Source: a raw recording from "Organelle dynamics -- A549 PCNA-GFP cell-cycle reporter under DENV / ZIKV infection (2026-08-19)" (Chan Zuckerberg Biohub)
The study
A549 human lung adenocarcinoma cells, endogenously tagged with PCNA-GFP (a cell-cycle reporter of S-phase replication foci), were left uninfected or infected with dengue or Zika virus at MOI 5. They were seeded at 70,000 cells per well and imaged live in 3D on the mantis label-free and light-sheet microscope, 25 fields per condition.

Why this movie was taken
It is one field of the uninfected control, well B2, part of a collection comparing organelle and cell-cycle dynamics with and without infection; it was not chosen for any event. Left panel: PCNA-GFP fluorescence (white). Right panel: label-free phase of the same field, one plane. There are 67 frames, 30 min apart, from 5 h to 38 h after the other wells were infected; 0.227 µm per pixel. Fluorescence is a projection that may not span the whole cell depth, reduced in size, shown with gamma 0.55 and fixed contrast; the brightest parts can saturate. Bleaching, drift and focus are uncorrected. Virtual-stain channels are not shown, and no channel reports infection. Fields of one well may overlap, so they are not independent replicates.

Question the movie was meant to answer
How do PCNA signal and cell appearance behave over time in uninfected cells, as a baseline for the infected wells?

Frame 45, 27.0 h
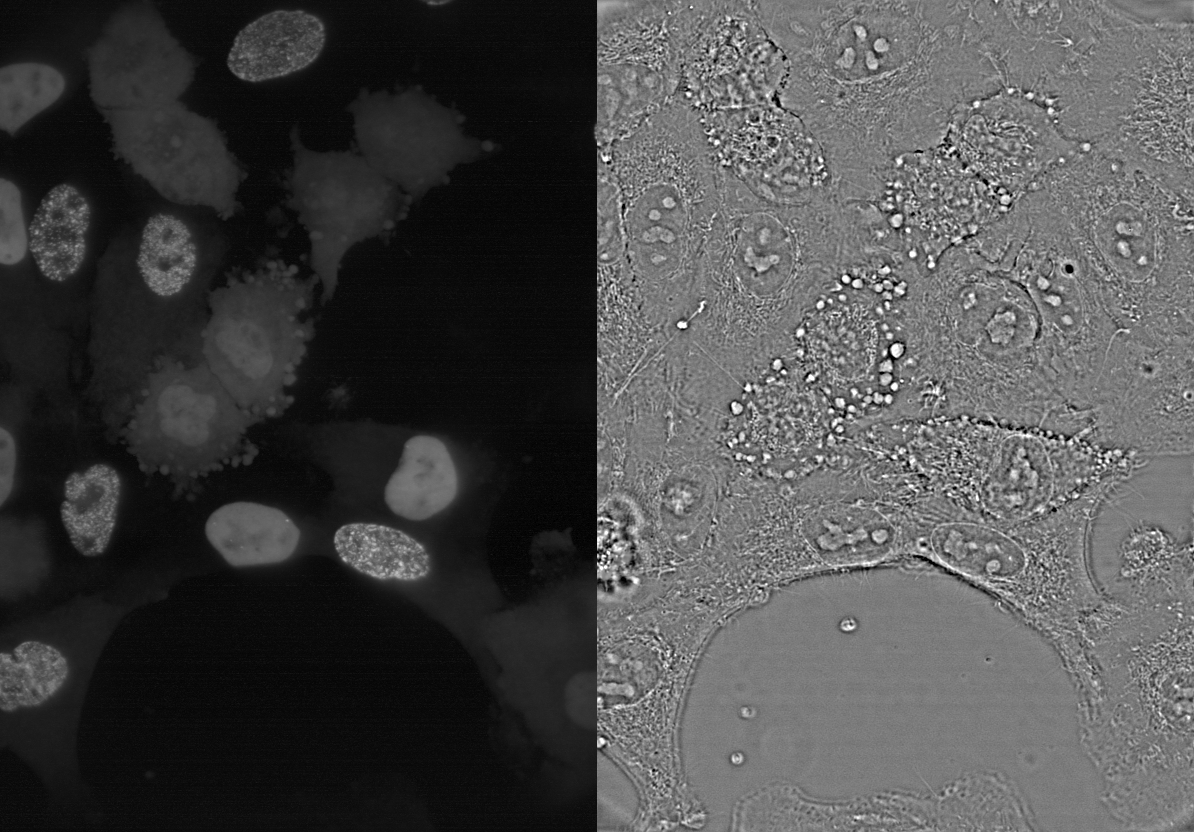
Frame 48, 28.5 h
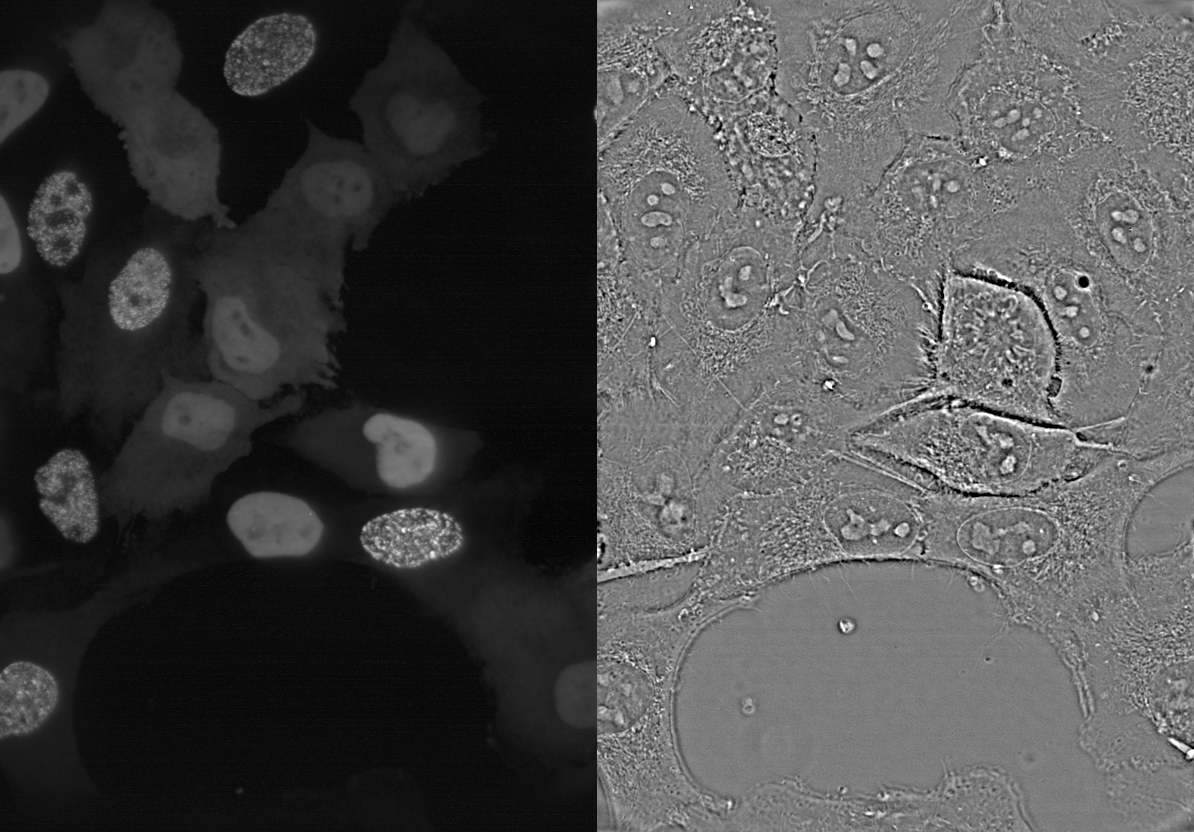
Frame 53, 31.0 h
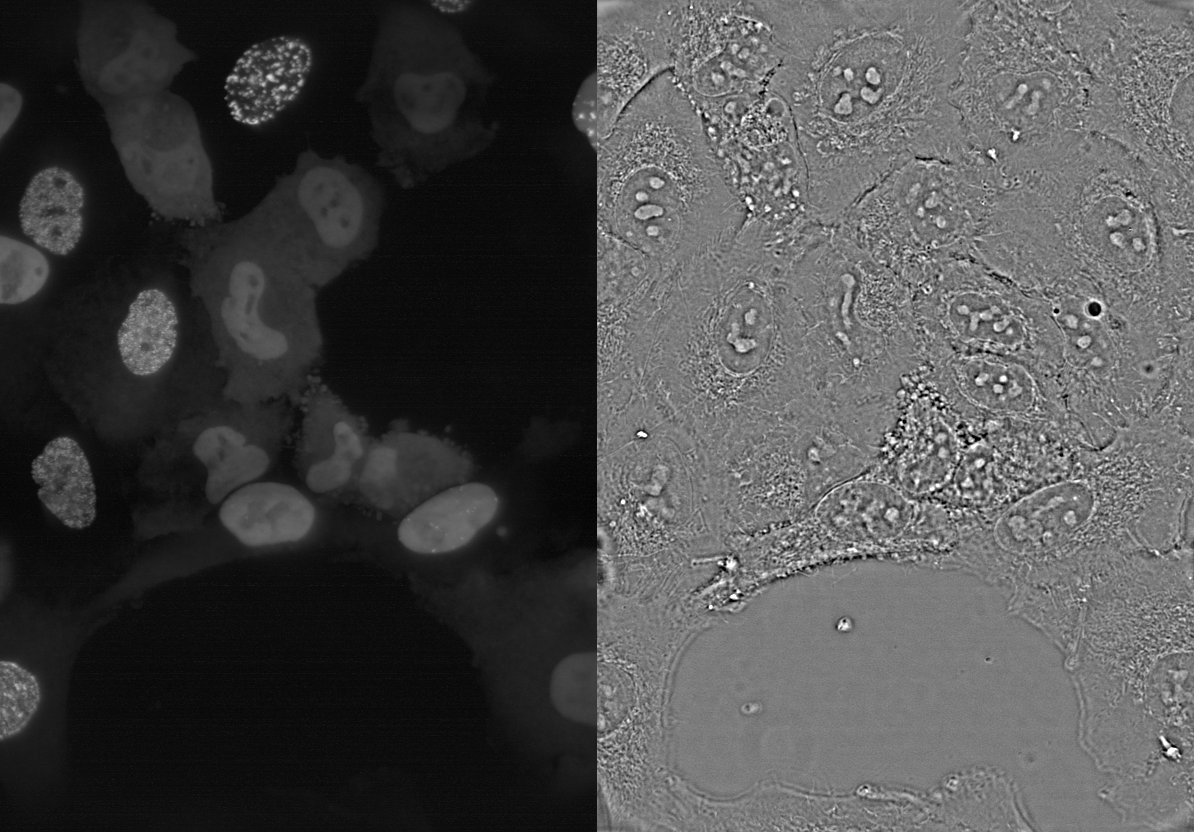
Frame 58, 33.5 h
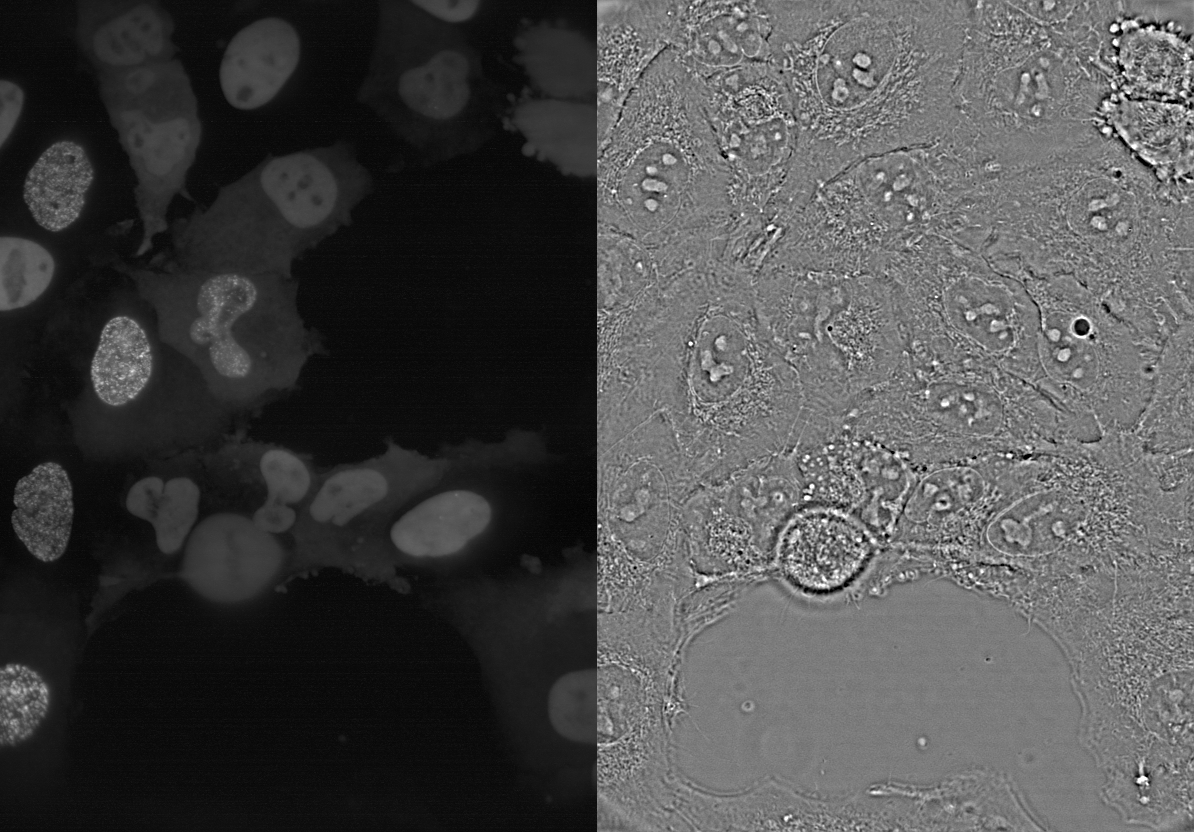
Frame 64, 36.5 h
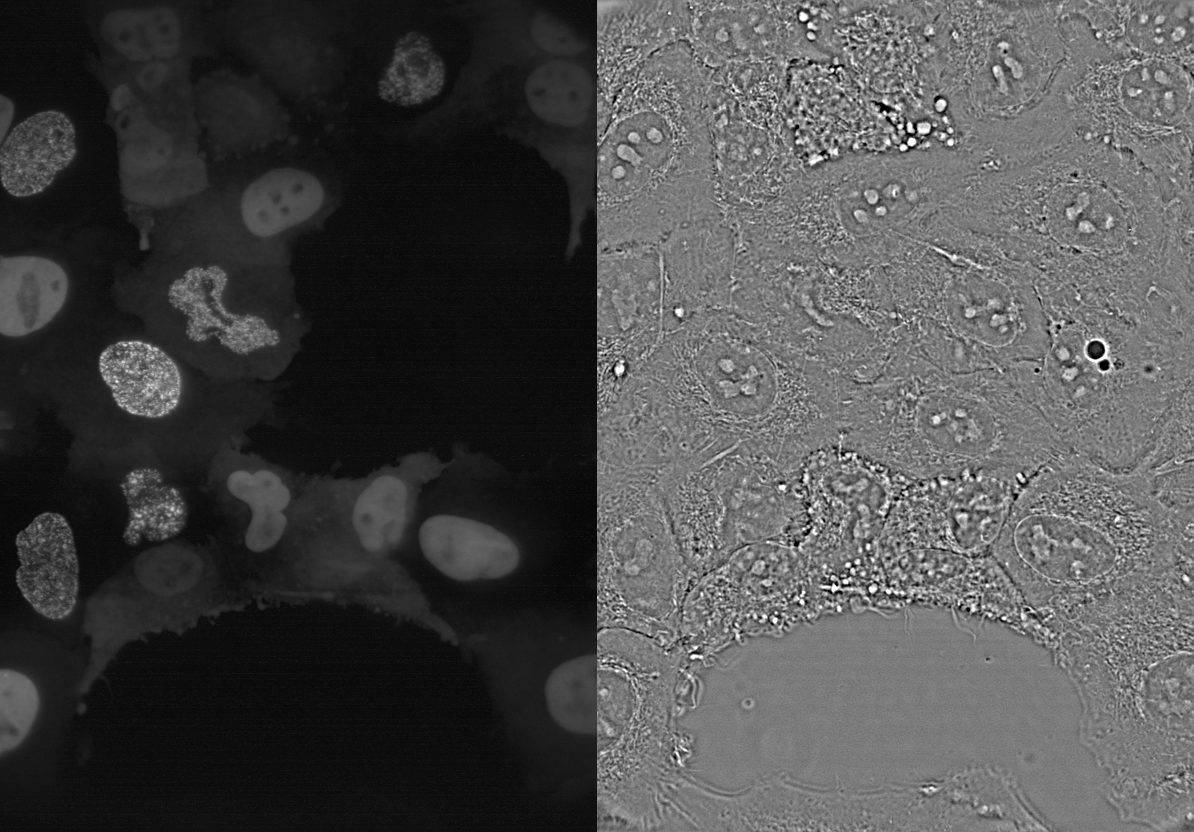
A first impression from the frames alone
The longest G2 phases belong to the cells stretched along the free edge. Seen: the two cells under the concave arc stayed evenly PCNA-filled for about 6.5-7 h after foci cleared (26.5 to 33.5 h and 31.0 to 38.0 h). The blebbing edge cell to their right took about 4-4.5 h. Most cells deeper in the sheet took about 2-3.5 h, with one exception near 4.5-5 h. S phase did not differ in the same way: the edge cells' 15-16 h matches the others. The two edge cells are not sisters and left S phase 4.5 h apart, so a shared birth time does not explain the match. Inference: edge tension, cell flattening or poor neighbour contact might delay mitotic entry specifically. Inherited damage or chance remains possible with so few cells.

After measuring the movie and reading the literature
Long G2 at one edge, not a rule
In this film the two cells under the curved free edge did wait longest (7 hours) between copying their DNA and dividing, but in other fields of the well only 1 of 3 edge cells waited that long while 14 cells away from any edge waited 7 hours or more, so an edge effect is not shown.

PCNA-GFP marks DNA replication as nuclear foci. When foci clear, S phase is over; when the signal spills through a rounded cell, mitosis has begun. The interval is G2. The first reader saw that two A549 cells under a concave free edge had the longest G2 in this field and suggested that edge tension or flattening delays mitotic entry.

The timing is real. The two edge cells took 7.0 h each, their blebbing neighbour 4.5 h, and seven deeper cells 1.5-5.0 h (median 3.0 h). The within-movie contrast has permutation p = 0.028, but was tested on the pattern that prompted it. S phase looks equal, though only one deeper cell here was timed from entry to exit.

The test the idea needs is whether edge position predicts G2 elsewhere. It does not clearly do so. Across five fields of one well I scored 58 S exits and 39 mitoses. In the other fields 1 of 3 edge cells was slow (7.5 h); two divided after 2.0 and 2.5 h. Of cells away from an edge, 14 of 46 informative ones reached 7 h, against 3 of 6 edge cells (p = 0.38). Edge against all others gives p = 0.51, or 0.29 by permutation within fields. Field 0004, gap-free from frame 20, has five cells undivided for 10-16 h.

Three results go against me. Of G2s seen to end in mitosis, 3 of 6 at the edge but 1 of 33 elsewhere lasted 7 h or more (p = 0.008), a comparison that drops the undivided cells. In frames with a free edge, edge cells were slower than those 40-200 µm away (p = 0.034; 0.012 by field), which vanishes without the discovery movie, where only 3 v 3 cells remain. And all three slow edge cells lay at concave margins. A modest concave-edge effect is therefore not excluded.

Seen: long, variable G2, at this edge and away from edges. Untested: tension, flattening, neighbour contact and DNA damage, none of which was measured. I infer ordinary variation with two slow cells side by side. The claim covers seven edge cells in one uninfected well only.

The record has no paper. Variable G2 with narrow S phase is known from PCNA reporters (PMC6423720). In the nearest paper tension promotes mitosis and crowding prolongs G2 (PMC7617330), opposite to the proposed effect. The undivided cells are an unpursued side point; p21-dependent G2 arrest is described in TP53 wild-type lung cancer lines including A549 (PMC11876327).

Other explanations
1. Edge tension, flattening or a concave arc lengthens G2. About 10%. For: concave-edge cells at 7, 7 and 7.5 h and the two contrasts above. Against: 2 of 3 edge cells in other fields were among the fast ones; longer G2 occurs with no edge; published tension effects run the other way (PMC7617330). The tests it needs (tension or curvature measured, ROCK inhibition, edge ablation) cannot be run here.

2. Crowding or low tension lengthens G2 (published mechanical checkpoint). About 5% as the cause of the two edge cells. For the wider data: cells in frames with no free area were slower than cells 40-200 µm from an edge (p = 0.0002 unstratified, 0.07 by field), confounded with field and time. Against: neighbours within 40 µm did not predict G2 (z 0.36).

3. Damage or p21 inherited from S phase. About 7% as the shared cause of these two; plausible for the spread. No damage marker, so untested. Spot count after S exit gave p = 0.16.

4. Mis-scored S exit or mitosis. About 3%. Transitions are sharp.

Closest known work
PMC7617330 (opened, passages read), the nearest: MDCK G2 3.0 ± 0.8 h at low and 4.6 ± 1.5 h at high density; low E-cadherin tension prolongs G2 through Wee1; expansion or stretch triggers mitosis. Same: G2 depends on mechanical setting. Differs: opposite direction, dense MDCK sheets.
PMC6423720 (opened, passages read): PCNA reporter in RPE, U2OS and H9; G2 highly variable between cells, S the narrowest phase, no correlation in most lines. Same: method, long G2 with ordinary S. Differs: cell types, no edge analysis.
PMC11876327 (opened, passages read): A549 with endogenous mRuby-PCNA; p21-dependent G1 and G2 arrests. Differs: damage and chemotherapy, no position analysis.
PMC5364389 and PMC5464964: search abstracts only; leads.
Left as new: nothing shown; only the unproven concave-edge idea.

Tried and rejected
- Distance cut-offs 30-60 µm: same answer. Border nuclei removed: p = 0.48, 0.34 by field.
- Free-area mask is conservative. Field 0004 had small gaps early (about 1-5% of the frame at f1 and f10 with a looser mask), none from f20; its five undivided 10-16 h cells left S at f35-47. Space outside the view is unknown.
- Late S exit (f40 or later): p = 0.55. Neighbours, nuclear area (z -1.5 to -1.7), PCNA level (z about -1.5): none significant. S v G2 length: rho 0.25, p = 0.24, ignoring censoring. Spots: p = 0.16.
- Cells already in G2 at f1 could not be timed and were left out. One duplicate track removed. Some S exits in border-clipped nuclei are less certain.
- Projection: if it missed part of the nucleus, late foci could be missed and G2 overestimated; not testable in these files. Abrupt clearing of the whole focus pattern makes a 4 h error unlikely. Bleaching and fixed gamma do not shift these timings materially.
- Infected wells not opened: not needed for an uninfected edge effect.

